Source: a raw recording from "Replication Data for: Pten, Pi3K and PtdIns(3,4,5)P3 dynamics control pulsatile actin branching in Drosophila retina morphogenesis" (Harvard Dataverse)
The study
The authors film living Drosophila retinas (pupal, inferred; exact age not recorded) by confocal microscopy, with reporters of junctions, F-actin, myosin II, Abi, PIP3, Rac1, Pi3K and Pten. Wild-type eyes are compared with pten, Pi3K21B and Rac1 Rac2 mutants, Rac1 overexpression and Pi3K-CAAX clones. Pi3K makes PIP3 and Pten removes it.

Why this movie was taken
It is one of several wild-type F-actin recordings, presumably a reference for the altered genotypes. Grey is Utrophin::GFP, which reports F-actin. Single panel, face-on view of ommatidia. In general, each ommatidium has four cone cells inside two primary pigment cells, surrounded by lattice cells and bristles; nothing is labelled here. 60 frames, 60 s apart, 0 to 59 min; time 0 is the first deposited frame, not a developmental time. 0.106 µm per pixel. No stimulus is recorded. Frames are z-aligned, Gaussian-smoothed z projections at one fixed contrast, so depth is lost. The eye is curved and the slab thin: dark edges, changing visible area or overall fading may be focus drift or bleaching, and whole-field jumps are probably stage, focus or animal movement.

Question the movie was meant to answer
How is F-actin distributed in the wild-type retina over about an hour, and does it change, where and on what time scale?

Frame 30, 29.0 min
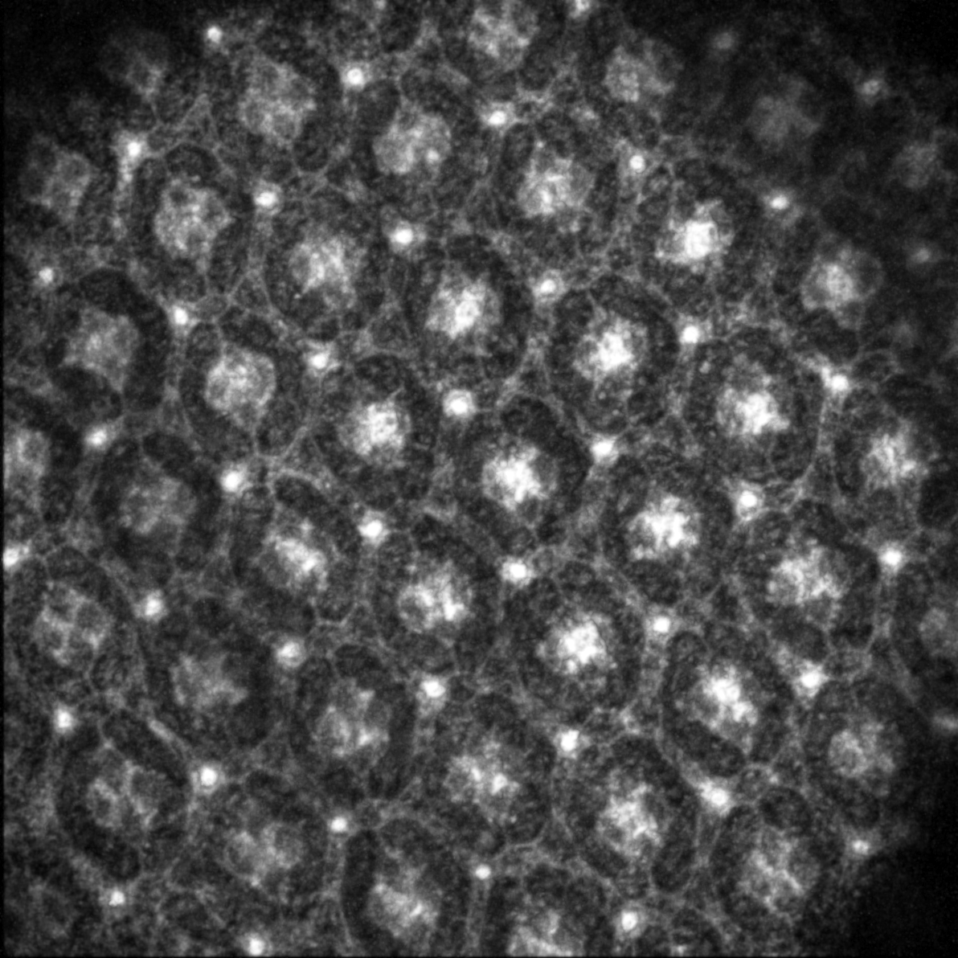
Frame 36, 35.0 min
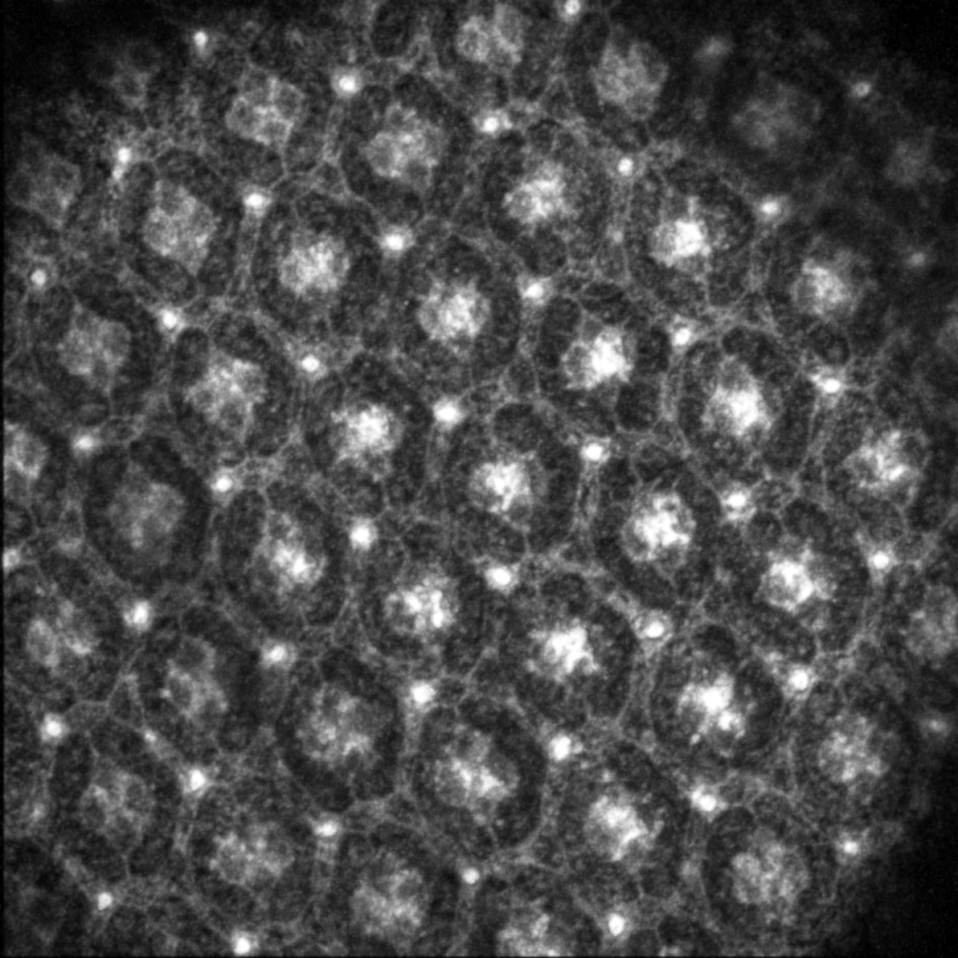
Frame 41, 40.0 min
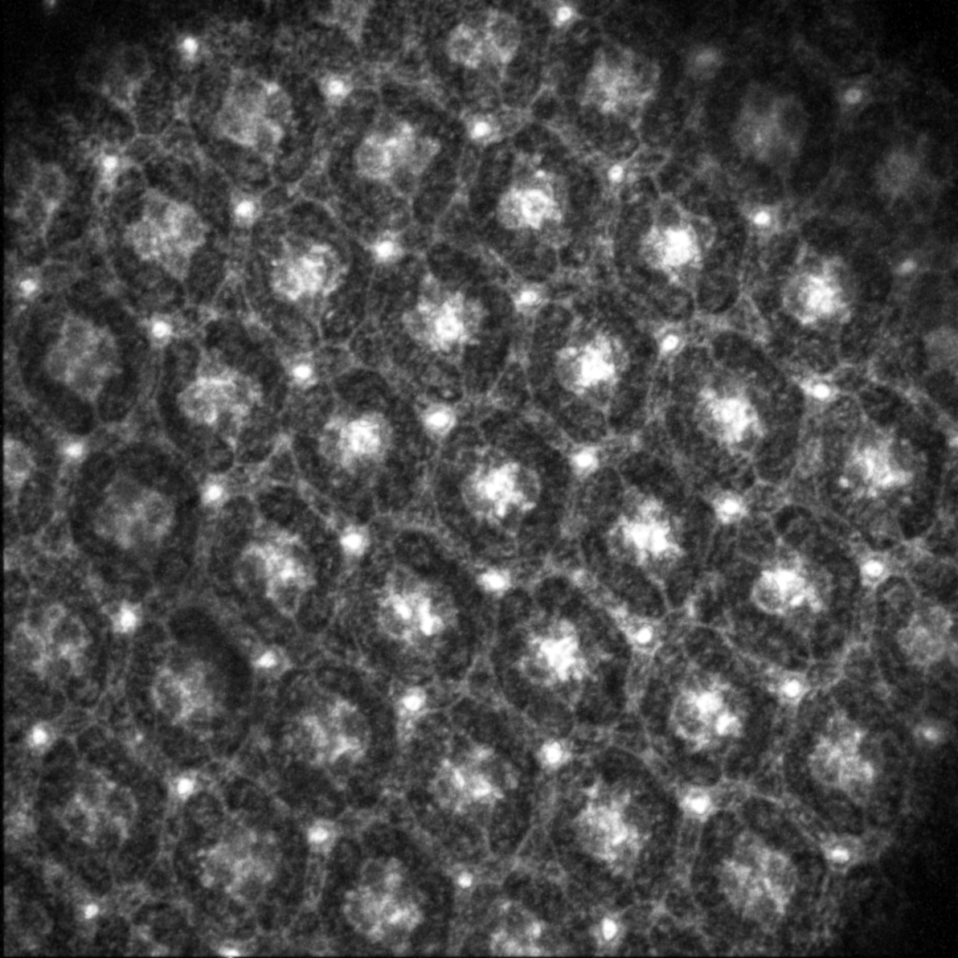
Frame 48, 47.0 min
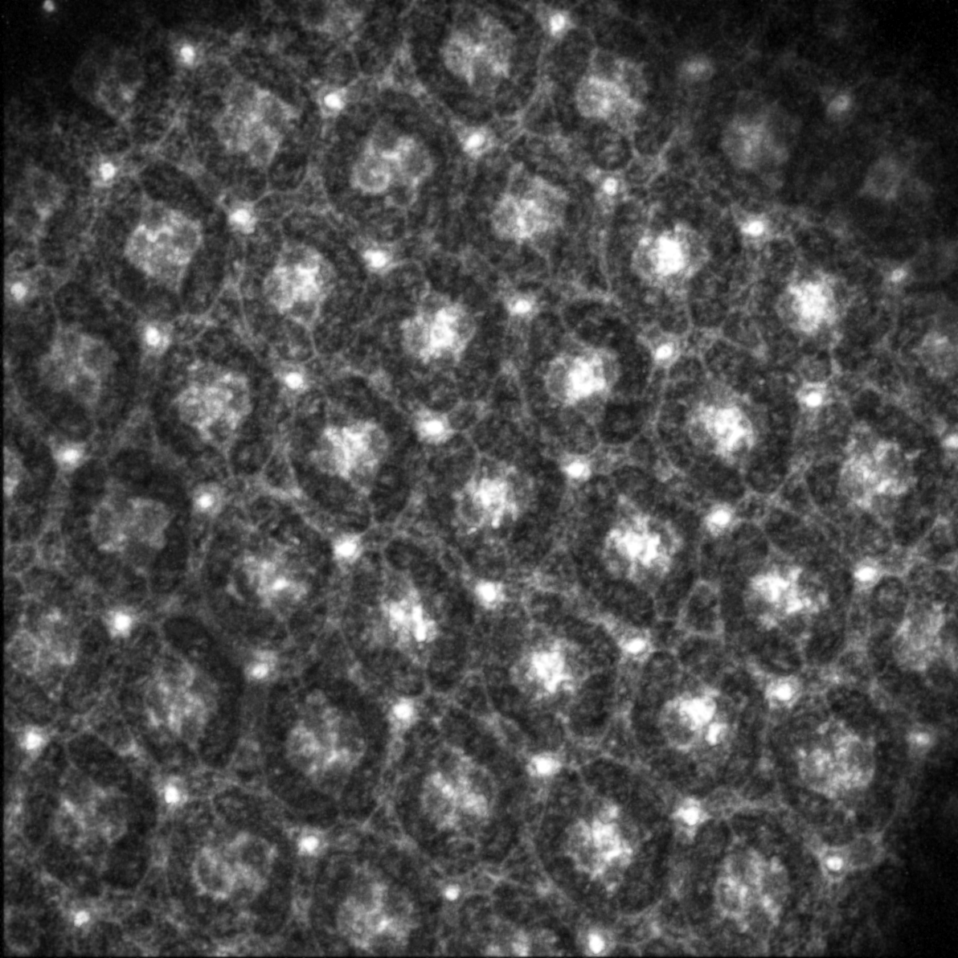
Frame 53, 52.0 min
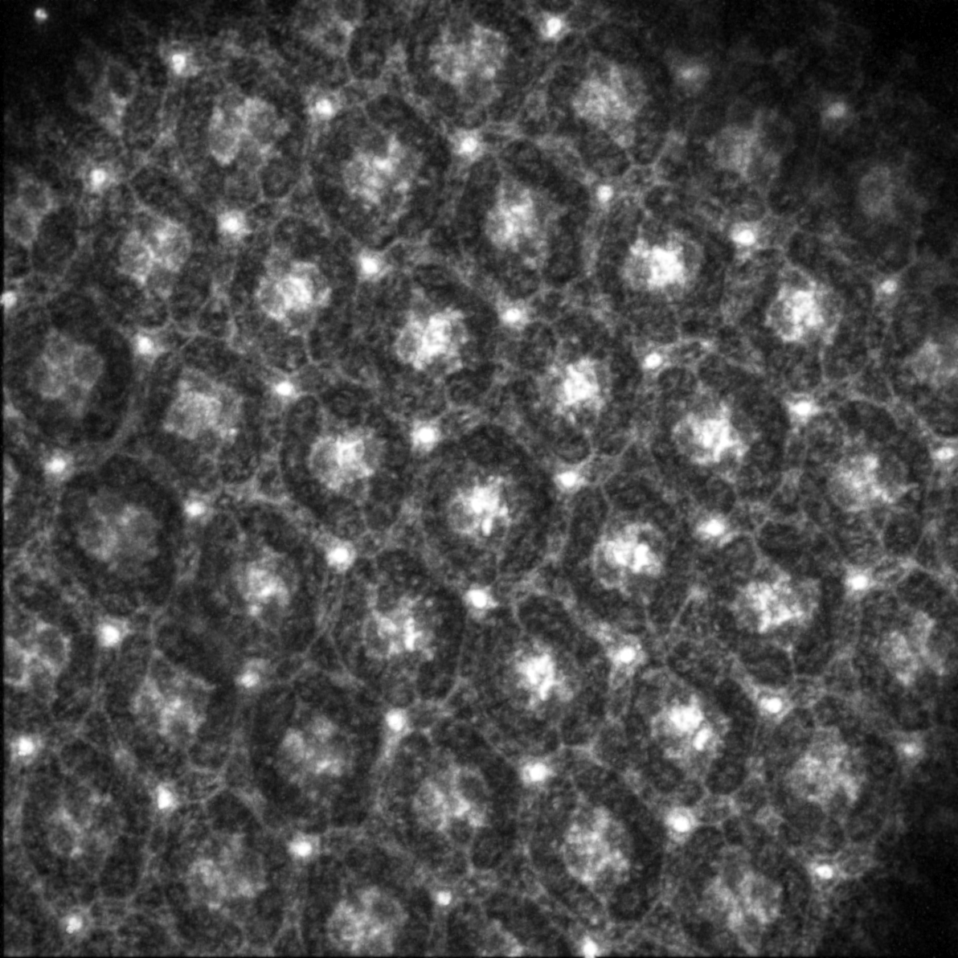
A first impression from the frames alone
A rounded, very actin-poor patch opens at the same pigment cell pole twice, about 10 min apart. Seen in frames: discrete rounded dark patches beside the cone cells at 35 to 37 min and 46 to 47 min, then filling with speckle; notes put them at 3 to 4 µm. A dark patch near the lower end of what looks like the same ring is also suggested at 6 min. Inference: focal disassembly, contraction drawing the network aside, or an organelle or vacuole pressing on the cortex. Its place near the pigment cell contact hints at a preferred site, which a general medial pulse does not explain.

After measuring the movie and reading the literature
Brief actin-poor patches in fly eye pigment cells
In one fly eye, the actin layer of a pigment cell twice thinned in a patch 3 to 4 micrometres wide for three to four minutes and then refilled, but this was one of 240 such dips counted around 17 units in an hour, and neither a special site at that spot nor a 10-minute rhythm was shown.

What could not be tested comes first: whether actin is pulled aside, taken apart or hidden by a dip of the surface. This movie has no myosin, membrane marker or z-stacks, and one frame a minute. The cause is untested.

Each ommatidium is ringed by two primary pigment cells with a thin, speckled actin mesh. The patch the first reader saw is there, in 1 ommatidium: in the right-hand cell, against the lower contact with its partner, at frames 36-38 and 46-49, 3.0-3.9 µm across. Signal there falls to 31-32 and recovers to 45 or more within about two minutes. At frame 37 the partner's side of the contact and the ring median do not fall with it, so whole-field focus or bleaching is excluded. Projection and smoothing could still turn a local surface dip into such a patch, and smoothing affects its apparent size.

The special meaning does not hold up. The spot was equally dark at frame 1 and nearly so at 5 and 7-10. The darkest points of the two episodes are about 2.7 µm apart relative to the cone cells, and a second patch opens on the cell's flank each time. In 17 rings of this eye I counted 240 dips in an hour; this cell's 4 rank 15, 16, 29 and 55. A deeper one appears at a similar pole of another ommatidium at frame 12.

Pooled by distance from the contacts, dips are near chance, and this pole holds 24 of 240 against 20. Two results go the other way: the upper pole of right-hand cells has 34 of 240, and without normalising each site 142 of 187 dips lie in the right-hand half. A static bias is therefore real in this view, and could be tilt. Recurrences at 8-13 min number 41 against 31.8, just inside the null range of 24-42, with an unplanned excess at 21-23 min; there is no clear autocorrelation peak at 10 min. Irregular recurrence is not excluded.

I infer ordinary fluctuation of the medial mesh: parts of one cell covary weakly (r 0.22, 0.25), with no positive link across the contact.

One other wild-type movie shows similar patches by eye; its count is confounded. Genotypes were not comparable.

The source paper was unavailable; its title announces pulsatile actin branching. PMC12848579, opened, describes a patchy medial mesh and oscillating primary cells. What remains is patch size, duration and count in one eye; four nearer papers could not be opened.

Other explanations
Alternatives to the best explanation:
1. Local dip or tilt of the apical surface out of the thin slab or projection, about 12%. For: depth is lost, and the right-hand half is darker throughout. Against: the partner's side of the contact, ring median and cone cells do not drop together with it. Needs z-stacks; cannot be run.
2. Organelle or vacuole pressing on the cortex, about 8%. For: rounded outline. Against: refilling in 1-2 min and many sites. Needs a membrane or organelle marker; cannot be run.
3. A site at the primary-cell contact that is special in itself, about 4%. For: both episodes abut it, and the upper pole of right-hand cells has an excess. Against: pooled contact test flat, and 24 of 240 against 20 at this pole.
4. Whole-field focus, bleaching, stage movement or shot noise, about 1%. Against: steady ring and cone signals, rising mean brightness, lag-1 autocorrelation 0.57.
Within the best explanation, and not separable here: contraction drawing the mesh aside (for: a brighter band divides the two dark patches), or local loss and regrowth (for: refilling with speckle). Neither was measured.

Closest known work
PMC12848579, opened, the nearest: before about 30 h APF primary cells have 'a sparser, patchy meshwork of apical-medial F-actin'; it reports area oscillation in individual primary cells, and cites pulsing medial-apical actomyosin in them. Same: cell type, network, patchiness, fluctuation. Left as new: only the size (3-4 µm), duration (3-4 min) and count of transient patches in one eye; the passages read give none of these, the rest of the paper was not fully read.
PMC7353141 (Blackie et al. 2020), PMC10737437 (Rosa-Birriel et al. 2024), PMC5856465 (Del Signore et al. 2018): tried, not in the open collection. PMC8908789 (Sidekick, Malin et al. 2022): tried, not open. They may already contain it.
PMC11001887, not opened, abstract only: basal actomyosin pulses in follicle cells; different tissue and surface.

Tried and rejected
Preferred site at this pole: not shown (24 of 240, uniform 20), but an upper-pole excess and a right-hand darkness bias were found. Ten-minute rhythm: not shown (41 pairs, null 24-42; no clear autocorrelation peak). Global focus or bleaching: rejected. Genotype comparison: abandoned, too few rings. Looser main-movie rerun (32 objects, some bristles or edge objects): not used. One run gave no output. Not run: myosin relation in the two-colour movies, z-depth, synthetic-patch recovery; the census did find the visible patches. Dips are not all independent and no multiple-test correction was made.

